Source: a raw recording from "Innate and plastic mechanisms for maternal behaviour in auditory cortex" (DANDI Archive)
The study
The authors imaged calcium in excitatory or inhibitory neurons of the auditory cortex of female mice while playing pure tones, pup distress calls, and calls morphed to be faster or slower. They ask how much of the cortex's sensitivity to pup calls is innate, and how experience with pups and oxytocin shape it.

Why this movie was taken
It is one of many recordings made before and during co-housing with a mother and litter. This one is the baseline of a pup-naive virgin female (C57BL/6). Tempo-morphed pup calls were played; the session name includes j1a, which the file lists as a non-prototype call. Sound times are not stored. In vivo two-photon imaging, one grey panel: a calcium indicator (not named in the file) in inhibitory neurons, brighter as calcium rises with firing. The clip runs 0 to 58.62 s in 230 frames, about 0.256 s apart, cut from raw frames 26-259 of 420. Each frame is a 5-frame running mean (1.3 s) with slight smoothing, so fast changes are blurred; flickering grain is photon noise. Contrast is fixed; motion and bleaching are uncorrected. Scale and orientation are not recorded. It was not selected for its content and may be uneventful.

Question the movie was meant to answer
Do inhibitory neurons in a naive female's auditory cortex change their calcium signal while morphed pup calls are played, and if so which cells and when?

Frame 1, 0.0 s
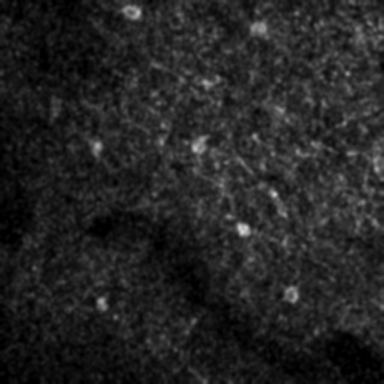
Inhibitory interneurons of a pup-naive female's auditory cortex carry the calcium indicator here. GABAergic cells are a minority of cortical neurons, which fits the eight or so scattered somata in this plane, with the unlabelled excitatory cells filling much of the space between them. Two or three somata are rings around a dim centre, as expected when the indicator stays in the cytoplasm and out of the nucleus; the compact, filled ones are probably cut off-centre or hold more calcium or indicator. Thin, partly beaded processes and a grainy haze between the cells are their dendrites and axons, and the dark winding band below them is probably a blood vessel, or the shadow of one nearer the surface.

When sound drives these cells, spikes open voltage-gated calcium channels, and the indicator brightens quickly and then decays over about a second. From other work, parvalbumin, somatostatin and VIP interneurons shape the timing and gain of excitatory responses; this label does not separate them. The recording asks whether tempo-morphed pup calls engage these cells before maternal experience.

At this moment the somata and neurites show only modest, uneven signal. One frame cannot separate resting calcium and indicator level from firing, so this serves as the reference.

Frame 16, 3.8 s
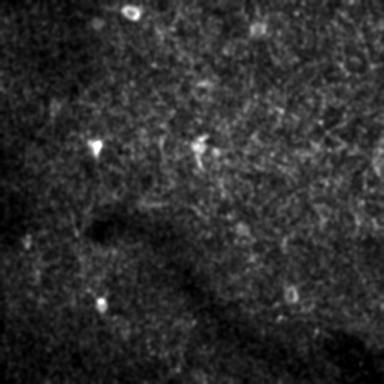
Subsets of the interneurons are firing at different times. The left-hand soma and the one beneath the dark band rise together by about 1.3 s, joined by a faint cell at the left edge, then sink by 3.1 s. By 3.8 s the first two are up again with the central cell, its short dendrites and the uppermost ring-shaped soma, while the neuropil brightens. Such a near-synchronous rise probably reflects shared excitatory drive, from a call or from a change in brain state; without sound times neither can be assigned.

Not all cells join in: the lower-right ring stays about level. The compact soma above it was brightest at the start and fades, so the 0.0 s frame probably caught it after firing and is not a resting reference for that cell. A beaded neurite nearby brightens again at 2.0–2.6 s without its neighbours, then fades, as local calcium entry would do. A small focus shift could add to the newly visible dendrites at 3.8 s.

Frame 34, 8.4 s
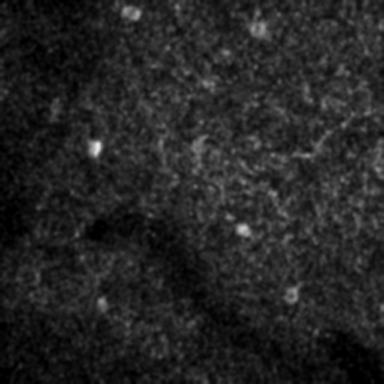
The shared activation is breaking up, each interneuron switching off on its own schedule. The central cell peaks at about 4.6 s and has dropped by 5.4 s; the soma beneath the dark band fades by 6.9 s and the uppermost ring declines gradually. The lower-right ring, so far level, brightens briefly at about 5–6 s, so cells also join late. The left-hand soma stays bright until 7.7 s before falling. A plateau of nearly 4 s outlasts the roughly one-second decay expected of the indicator plus the averaging, so that cell probably kept firing, through longer synaptic drive or weaker adaptation.

The neuropil dims slowly over the same seconds, as dendrites and axons across the field clear their calcium. The compact soma above the lower-right ring brightens at 8.4 s, once the others have dimmed; this shows separate timing, not a handover of inhibition between cells. A long, thin neurite on the right appears at 4.6 s and persists, consistent with lasting calcium in a dendrite or axon; its parent soma cannot be identified. A very slight slip of the tissue near 8.4 s may contribute to these late changes.

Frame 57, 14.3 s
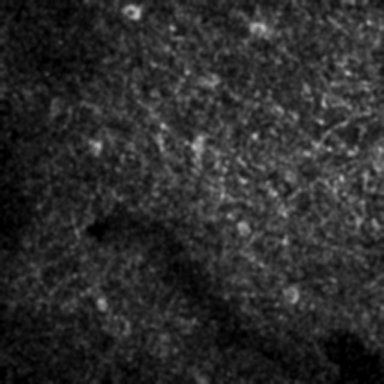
The interneuron network goes through a quiet spell, then its fine processes light up together. The left-hand soma falls by 9.5 s and stays low, as calcium is cleared after its long plateau. The compact soma dips, is bright again at 10.5–11.3 s, then fades, so it follows its own rhythm. The upper-right ring is dim at 11.3 s and bright by 12.3–13.3 s, when a faint cell near the left edge, not the one that rose at 1.3 s, also brightens briefly.

Between 13.3 and 14.3 s, dendrites, axons and puncta brighten by roughly half across the field, beyond the dark band too, along with the central cell, while most other somata barely change. The somata keep their places and nearly their outlines, so calcium entry into the neurites explains this better than a focus shift. Shared synaptic drive to many dendrites, or firing in axons of cells outside this plane, would do it. The rise comes about 10 s after the one near 3.8 s; a call or arousal could supply the drive, but neither is shown. The long right-hand neurite dims near 10.5 s and returns, from changing calcium or slight drift in focus.

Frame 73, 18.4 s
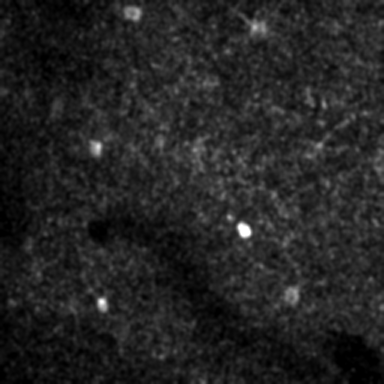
The compact interneuron above the lower-right ring fires strongly: its calcium jumps between 17.7 and 18.4 s to the highest level so far. The cell was already in view at 17.2 s and only modestly bright at 17.7 s, and its neighbours barely change, so refocusing alone cannot explain the jump. A spike burst opening voltage-gated calcium channels probably does. The soma beneath the dark band rises earlier, from 17.2 s, and the left-hand soma modestly. The lower-right ring stays roughly level, so recruitment is selective. A call could have driven this, but so could spontaneous activity.

The neurites stay bright until about 16.4 s, then fade together over the next 2 s, as pumps and exchangers clear their calcium. The somata hold their places meanwhile, which favours falling calcium over a change of plane. The compact soma was hard to see mainly because the neuropil around it had brightened; its own signal had already fallen by 12.8 s. The burst starts about 4 s after the neuropil rise, as its smaller brightening at 8.4 s followed the first rise, too few cases to exclude chance.

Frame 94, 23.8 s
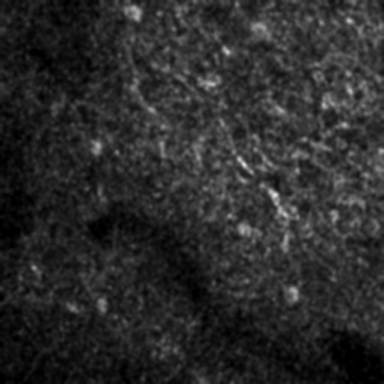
The compact interneuron's burst ends: its calcium stays high at 19.5 s, falls steeply by 20.2 s and is low by 21.0 s. Pumps and exchangers probably clear the calcium once spiking stops. As it falls, other interneurons rise together. The left-hand soma and the one beneath the dark band peak at about 20.7–21.5 s, the upper-right soma brightens by about three-quarters to its peak at 21.5 s, and two faint cells near the left edge appear with them. The lower-right ring changes only a little, so shared excitation of a subset explains this better than focus.

By 23.0 s these somata have dimmed, while dendrites and axons begin to show across the upper right and centre and stay to 23.8 s. A segmented neurite above the compact soma, already faintly visible at 13.3 s, brightens in place, as calcium entry would do. The upper-right ring blurs as its signal falls and nearby processes brighten, so slight drift in focus may add. Neurite calcium can come from synaptic input or from axons of cells outside the plane, so it need not follow these somata. The long right-hand neurite is gone by 21.0 s, when the neuropil is at a low point.

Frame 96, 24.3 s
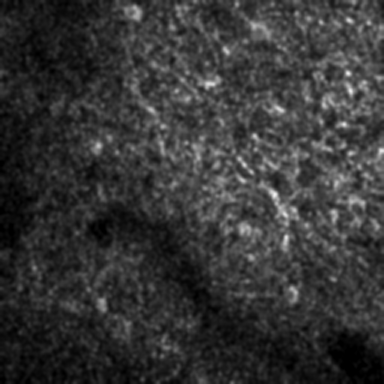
The interneurons' fine axons and dendrites take up calcium together over half a second while their somata do not join in. Between 23.8 and 24.3 s, puncta and haze strengthen across the whole field, most in the upper right and centre, outlining dark round gaps that are probably unlabelled excitatory cell bodies wrapped in inhibitory neurites. The left-hand soma and a small cell beside the soma below the dark band fade, and the compact soma stays modest, with no new burst.

The neuropil rises beyond the dark band too, while the uppermost and lower-right rings keep their place and brightness. A change of plane would not easily do that, so broad synaptic drive or axonal firing is the likelier cause. Slight drift in focus may still reshape single structures, such as the upper-right cell, where a process emerges. This is the third such rise, again about 10 s after the last. Calls at a fixed interval could pace it, directly or through arousal, though none is shown. In visual cortex too, neuropil follows stimuli more reliably than neighbouring somata (PMC5519560).

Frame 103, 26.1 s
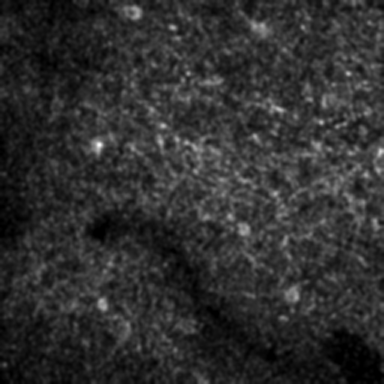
The left-hand interneuron starts firing as the calcium wave in the fine neurites subsides. The neurites are brightest near 24.8 s, still bright at 25.1 s, then dim through 26.1 s, first in the upper right and a little later beyond the dark band. Pumps and exchangers clearing calcium from many thin processes would give such a field-wide decline. The lower-right and uppermost rings become easier to see as the haze thins, with little change in their own signal. The long right-hand neurite returns as the bright central segment dims, so slight drift in focus may add to changes in single processes.

The left-hand soma is faint at 25.1 s, brightens by 25.6 s and is the brightest cell body by 26.1 s, with about 1.7 times its earlier signal over the surroundings. No other soma matches that, so spike-driven calcium entry is the likely cause. It begins about 1.5–2 s after the neuropil rise, as a late answer to the same drive or independently of it. The compact soma regains a clear outline but shows no new burst.

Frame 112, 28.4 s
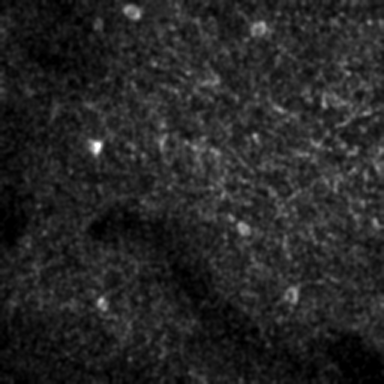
The left-hand interneuron probably keeps firing. Its soma remains the brightest cell body throughout and becomes fuller and brighter by 27.6–28.4 s, nearly 3 s after it first lit up. Calcium from a single brief burst should be falling by then, even with the averaging, so repeated spiking is the likelier source, resembling its earlier plateau. Its changed outline means refocusing may add to the brightness, and a call cannot be told from spontaneous drive.

The other somata mostly gain contrast as the neuropil calcium around them clears. By 28.2 s the upper-right cell has changed from a blur to a ring, slightly brighter than before, the lower-right cell shows its dark nucleus at nearly the same brightness, and a faint cell appears beside the uppermost one. The compact soma rises modestly at 27.1–27.6 s and falls back, with no burst like that at 18.4 s. Neurites on the right hold their brightness to 27.1 s and then fade, while a long process there becomes more continuous. The soma at the right edge also dims after 27.1 s, probably through falling calcium.

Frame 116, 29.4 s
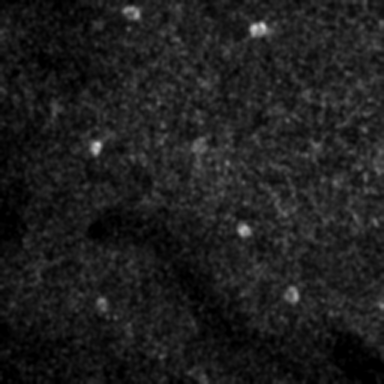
The left-hand interneuron probably stops its sustained firing as the upper-right one becomes more active. The left-hand soma dims step by step from 28.7 s but is still clear at 29.4 s, a gradual fall that fits calcium being pumped out once spiking slows. The upper-right soma changes little until 28.9 s, then becomes the brightest cell body by 29.4 s. Spike-driven calcium entry is a reasonable guess, but its ring turns into a two-lobed body, so slight refocusing may add.

The fine dendrites and axons fade across the right and centre to their low level, about 5 s after they lit up, as their calcium is cleared. A pale central cell body shows through as the haze thins, the lower-right ring stays about level, and the faint cell beside the uppermost ring disappears. The compact soma changes little and the soma beneath the dark band dims, so the cell bodies here show no shared response to a call.

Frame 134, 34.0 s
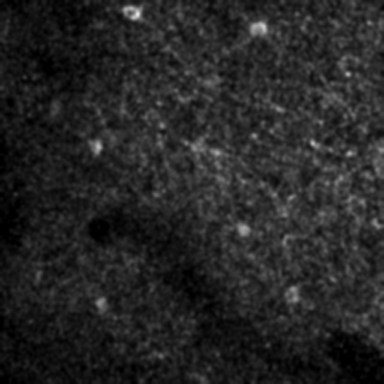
The fine dendrites and axons light up together again, after about 4 s in which the network mostly quietens. The left-hand soma dims by 31.7 s and the compact soma by about 31.0 s, probably as calcium is cleared. The upper-right soma stays brightest until 33.3 s, probably through continued firing. A segmented neurite above the compact soma shows from 30.2 to 32.5 s, then fades as central processes emerge.

Between 33.3 and 34.0 s, puncta and haze rise across the upper right and centre. The uppermost soma brightens with them, while the other somata are level or dimming, so synaptic drive is reaching neurites widely but firing few of these cells.

The neuropil rises now begin near 3.6, 13.8, 24 and 34 s, about 10.2 s apart. Spontaneous activity rarely keeps such regular time, so calls at a fixed interval are a good candidate, exciting the neurites directly or through the arousal and small movements that sounds can provoke in mice (PMC9905016). Without sound times that remains an inference.

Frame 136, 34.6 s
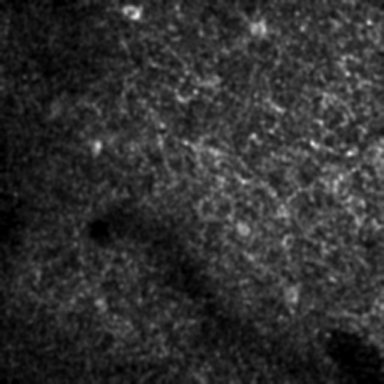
Calcium goes on rising in the interneurons' fine dendrites and axons but not in their cell bodies, so this repeats the 24.3 s episode about 10 s later. From 34.0 to 34.6 s, puncta and haze strengthen across the upper right and centre and more faintly beyond the dark band, outlining round gaps beside the compact soma, probably unlabelled excitatory cells wrapped in inhibitory neurites.

Many of the puncta and segments that brighten are the same ones as near 24 s, and several already visible at 34.0 s brighten in place while the uppermost ring keeps its outline. The same set of synapses and axons is therefore probably driven again. The upper-right soma loses its ring and grows short processes at its edge, much as at 24.3 s, and the lower-right cell looks pointed as neurites brighten against it, so a small repeated shift in focus could accompany the response. The soma beneath the band fades and the compact soma dims slightly; no soma shows a new burst.

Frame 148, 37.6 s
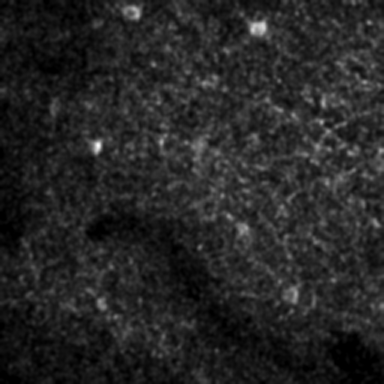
The calcium wave in the interneurons' neurites peaks and fades, and two cell bodies brighten as it goes. Dendrites and axons strengthen until about 35.3 s, then dim steadily to 37.6 s. A V-shaped pair of processes above and to the right of the compact soma brightens and fades in place, as calcium entry followed by clearance would do. A branched neurite farther up emerges from 36.1 s while its neighbours fade; it may hold its calcium longer, or slight drift in focus may reveal it.

The left-hand soma, faint at 36.1 s, brightens steadily to 37.6 s. The upper-right soma shows a short process at 36.6 s, then becomes a compact body with about 1.6 times its earlier signal. Spiking probably drives both, since the lower-right ring rises far less. The left-hand soma also began to rise just after the previous neurite episode, at 25.6 s, so it may be answering the same recurring drive a second or two late; two cases cannot establish that. The compact soma re-emerges without a burst.

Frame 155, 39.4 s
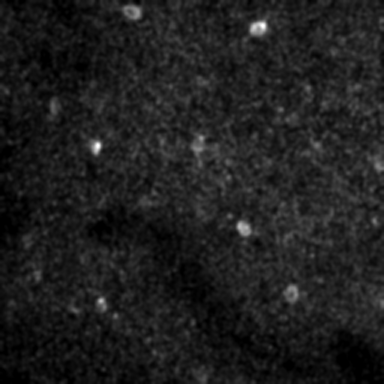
The left-hand and upper-right interneurons reach a peak of calcium while the last of the neurite signal clears. The left-hand soma climbs to about 38.9 s and has begun to fall at 39.4 s; the upper-right soma peaks at about the same time and stays bright. Rises lasting some 2 s point to repeated spiking in both. Fine dendrites and axons remain faintly visible to 38.4 s, then nearly vanish by 39.4 s. The branched neurite on the right loses one arm first while its beaded arm becomes more continuous; by 39.2 s the far end has faded and only the base remains, through calcium clearance with perhaps slight drift in focus.

The lower-right ring and the soma beneath the band stand out as the haze thins, and the central cell re-emerges. The compact soma is dim until 38.9 s, then bright and rounded by 39.4 s, about twice its signal half a second before. That is probably the onset of spiking, about 5 s after the neuropil rise began, although the tissue just starts to slip at that moment.

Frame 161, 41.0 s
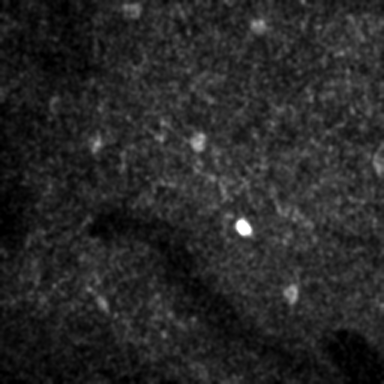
The compact interneuron fires a second strong burst just as the brain moves under the microscope. Its calcium climbs from 39.4 s, reaches the display limit by about 40.0 s and stays there to 41.0 s. The earlier burst, near 18 s, reached a similar level with the tissue almost still, and the lower-right cell brightens far less, so spike-driven calcium entry is still the best explanation. Calcium held this high suggests repeated spiking.

The movement is real, and it probably changes depth too. The tissue slides by about a tenth of a soma's width from 39.4 s, the largest slip so far. The left-hand, upper-right and uppermost somata and the one beneath the band all dim within these 1.5 s, the last becoming elongated; the central cell swells into a rounder body, and the right-edge cell becomes a partial ring. Loss of focus probably explains much of that, so it cannot be read as silence. A burst together with movement could mean that arousal or a startle drove both. It could also be a late response to the neuropil wave, as near 18 s, though no strong burst followed the wave near 24 s.

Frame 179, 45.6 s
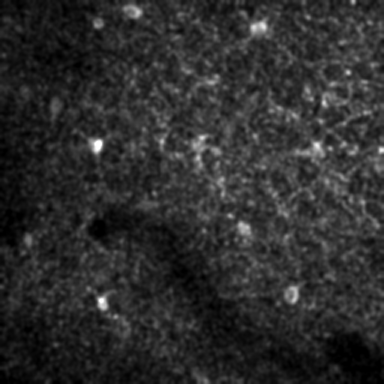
Brain movement peaks and reverses, and several interneurons emerge from it with high calcium. By about 42.0 s the tissue has slid roughly a quarter of a soma's width, and the left-hand, upper-right, uppermost and below-band somata nearly vanish together; by 43.8 s it is almost back. The compact soma dips at the same moment and regains the display limit at 43.0–43.5 s, so its dip is probably loss of focus within one long burst. It falls to a modest level by 45.6 s, as spiking stops and calcium is cleared. The lower-right cell is brightest at 43.3–43.5 s, from its own firing or from passing best focus.

The upper-right soma and a faint cell near the left edge then rise by 44.0–44.5 s well above their levels before the movement, so shared excitation probably drives them; the left-hand soma mainly regains its earlier level before climbing further. A star-shaped body with processes also brightens on the right.

Dendrites and axons light up again between 44.8 and 45.6 s, about 11 s after the previous rise, with the tissue now steady and the lower-right ring sharp. That supports calcium entry on a recurring drive rather than a repeat of the movement.

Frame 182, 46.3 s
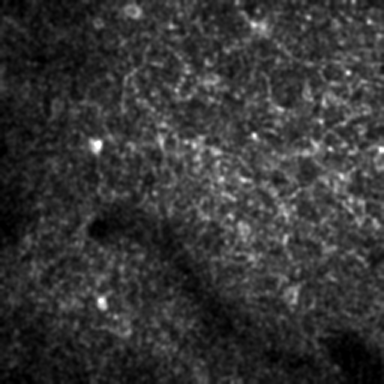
Calcium keeps rising in the interneurons' fine dendrites and axons as most cell bodies fade, repeating the pattern near 24 and 34 s. Over 45.6–46.3 s puncta and short segments above and around the compact soma brighten steadily in place, many of them the same ones as in those episodes, and the haze rises beyond the dark band too. The tissue holds steady sideways, so broad synaptic drive or axonal firing explains this better than the movement seen near 42 s.

The upper-right soma shrinks to a ragged body with processes at its edge, the lower-right ring becomes pointed, and the compact soma and the small cell beside the uppermost ring dim. Falling calcium in these cells, brightening neurites against them and perhaps a small shift in depth could each contribute. The left-hand soma stays bright, whereas it faded at 24.3 s, so its calcium is probably still high from recent spiking. A call, movement or arousal could drive the wave; none is shown.

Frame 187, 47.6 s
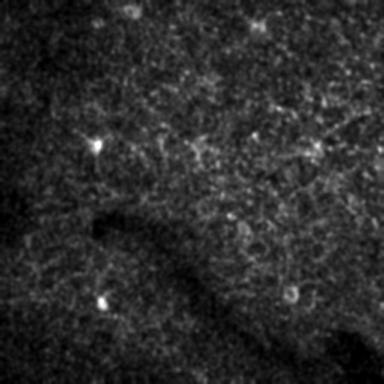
The calcium wave in the neurites passes its peak and the left-hand interneuron rises again. Fine dendrites and axons stay bright until about 46.8 s, then begin to fade across the upper right and centre, as calcium is cleared. A curved neurite in the upper centre persists to 47.4 s and is nearly gone by 47.6 s. The lower-right cell regains its ring with a faint partner beside it, and the small cell beside the uppermost ring returns.

The left-hand soma and the one beneath the dark band both dip near 47 s and recover by 47.6 s, when the left-hand cell also shows short processes. The lower-right ring dips and recovers with them, so a small change in depth at the height of the wave is plausible; a pause and return of firing could add. Such a shift would reshape single cells, but the neuropil fades over the whole field. The star-shaped cell on the right sharpens along with its long process. The compact soma shows no burst.

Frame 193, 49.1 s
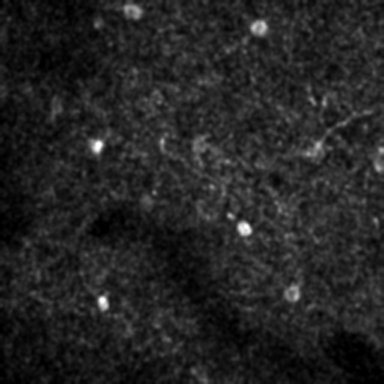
The compact interneuron probably starts a third strong burst as the neurite calcium clears. Its soma is faint until 48.1 s, then brightens from 48.4 s to near the display limit by 48.9–49.1 s. The lower-right ring stays roughly level, so spike-driven calcium entry is likely, although the soma also gains a sharper outline. Clear bright phases in this cell have now followed three of the four neurite episodes since 14 s, each by about 3–5 s. Rebound firing, a late response to a call or chance could each produce that pattern.

The left-hand soma and the one beneath the dark band peak first, at about 48.1–48.6 s, and are falling by 49.1 s, so they probably fired just before the compact cell. The upper-right cell changes from a ragged body to a clear ring and brightens by about half, which firing and slight refocusing could share. The right-edge ring returns. On the right, the long process becomes continuous with the star-shaped cell as that cell's other arms fade, so it is probably its dendrite.

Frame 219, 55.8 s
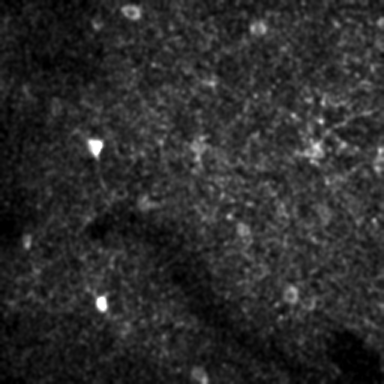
The active set of interneurons turns over before the neurites light up again. The compact soma is already dimmer by 50.2 s and low by 52.5 s, while the lower-right ring stays clear to 51.5 s, so its burst probably ended and calcium was cleared. The upper-right soma is bright from 50.2 to 53.5 s, then fades. Several other cells rise together at 51.5–53 s: the soma beneath the dark band climbs to the display limit by 52.5 s and stays there, a cell with a side process appears just above the band, the star-shaped cell peaks, and faint cells at the left edge return. The tissue hardly moves, so shared excitation is likely. The left-hand soma, dim at 50.2–51.5 s, also touches the limit near 52.5 s and holds it by 54.8–55.8 s. Repeated spiking is likely in it and in the soma beneath the band, though its wider outline and newly visible lower process leave room for a focus change.

The neuropil brightens again across the field from about 54.5 s, most visibly around the star-shaped cell, about 9–10 s after the last rise and again fitting a recurring driver. Nothing shown ties this to a call.

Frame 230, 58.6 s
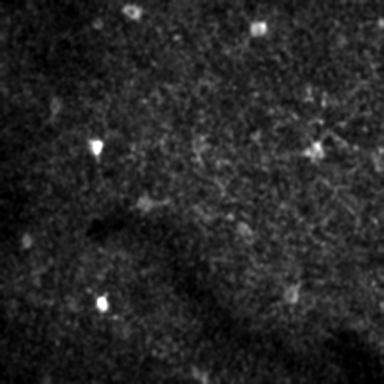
Two interneurons probably keep firing while the neurite brightening dies away. The soma beneath the dark band has now stayed near the display limit for about 6 s and the left-hand soma for nearly 4 s. That is too long for one brief burst, though saturation hides any dips. The left-hand cell's lower process fades and its outline narrows, so focus may still matter there.

The upper-right soma is a dim ring until 57.3 s, then climbs to a compact, bright body by 58.6 s, probably with renewed spiking. The lower-right ring becomes pointed, and the cell above the dark band, lost by 57 s, reappears with its process. The star-shaped cell stays bright as its long dendrite breaks up and another process joins it, so calcium in single branches or slight refocusing is changing.

The neuropil rise peaked near 56 s and was weaker than those near 25, 35 and 46 s, but it spread over most of the field and kept their timing. A tiring response to a repeated driver is one possible reason. The compact soma shows no burst before the clip ends. Without sound times, no cell's activity can be assigned to a call.

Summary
Inhibitory interneurons use spikes and synaptic input to raise intracellular calcium, which brightens the indicator; pumps and exchangers then clear it. Here two kinds of activity are visible. Fine dendrites and axons brighten over the whole field six times, with onsets near 3.6, 13.8, 24.1, 34.3, 45.3 and 54.5 s, about 10.2 s apart on average. Their signal rises 1.4- to 2-fold within 1–2 s and fades over about 3–5 s, and from 14 to 46 s largely the same puncta and segments light up.

The somata are patchier. The compact interneuron has the clearest bursts, at 17.7–20 s, 39.4–44 s and about 48.4–50 s. The left-hand soma has long bright phases (3.8–8, 25.6–29, 36.5–39 and 44–49 s), and it and the soma beneath the dark band, probably a vessel, reach the display limit from about 52.5–55 s and stay there to 58.6 s. Groups of cells also rise together near 1–1.5, 4, 20.5–21.5, 44–45 and 51.5–53 s.

One real movement crosses the clip. Between 39.4 and 43.8 s the tissue slides by up to a quarter of a soma's width, and most somata nearly vanish and return. The neurite waves do not look like that: the tissue stays in place and most soma outlines hold, so calcium is their likelier cause, with small changes in depth a possible addition.

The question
The movie answers the question partly. Calcium does change in inhibitory neurons of this naive female. The regular neuropil waves are the strongest sign of a repeated drive, and calls at a fixed interval are a good candidate. Among cell bodies, the compact cell's jump at 17.7–18.4 s is the firmest, because its neighbour stayed nearly level and the tissue almost still; its burst at 39.4 s coincides with movement, and its dip near 42 s is probably loss of focus. The left-hand cell and the one beneath the band probably also fire, but no soma follows the 10 s rhythm reliably.

The movie cannot show that calls caused any of this, because sound times are absent, nor whether the morphs differ or experience matters. The running mean also blurs response timing.

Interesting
1. The neuropil keeps 10 s time on both sides of the vessel, while somata are far less regular. Four other recordings from the same study, two of them from this animal, show no such clear rhythm. In visual cortex, neuropil also follows stimuli more reliably than neighbouring somata (PMC5519560). I am confident of the recurrence, moderately confident that it is calcium, and unsure of the cause: calls, arousal, or small movements that sound provokes (PMC9905016). Align the raw frames to sound, running and pupil records, and add a calcium-independent fluorophore, since a few microns of depth change can alter boutons while barely affecting somata (PMC7318612).

2. The compact cell's three bursts begin about 3–5 s after neuropil onsets, with a smaller rise near 8.4 s fitting too; the waves near 24 and 54 s brought no burst. This could be rebound firing, disinhibition, a late response or chance, and one burst came with movement. Confidence is low. Test burst timing against shuffled data over many trials, then record from the cell electrically.

3. The left-hand soma and the one beneath the band often rise together (1.3, 3.8, 20.7, 44–45.6 and 48.1 s) and end in long, saturated plateaus, while the compact cell varies independently of them. Shared input, a common cell class or higher indicator expression could explain this. Confidence is moderate for the pattern, low for the cause. Volumetric imaging, paired recording and later staining for parvalbumin, somatostatin and VIP would help.

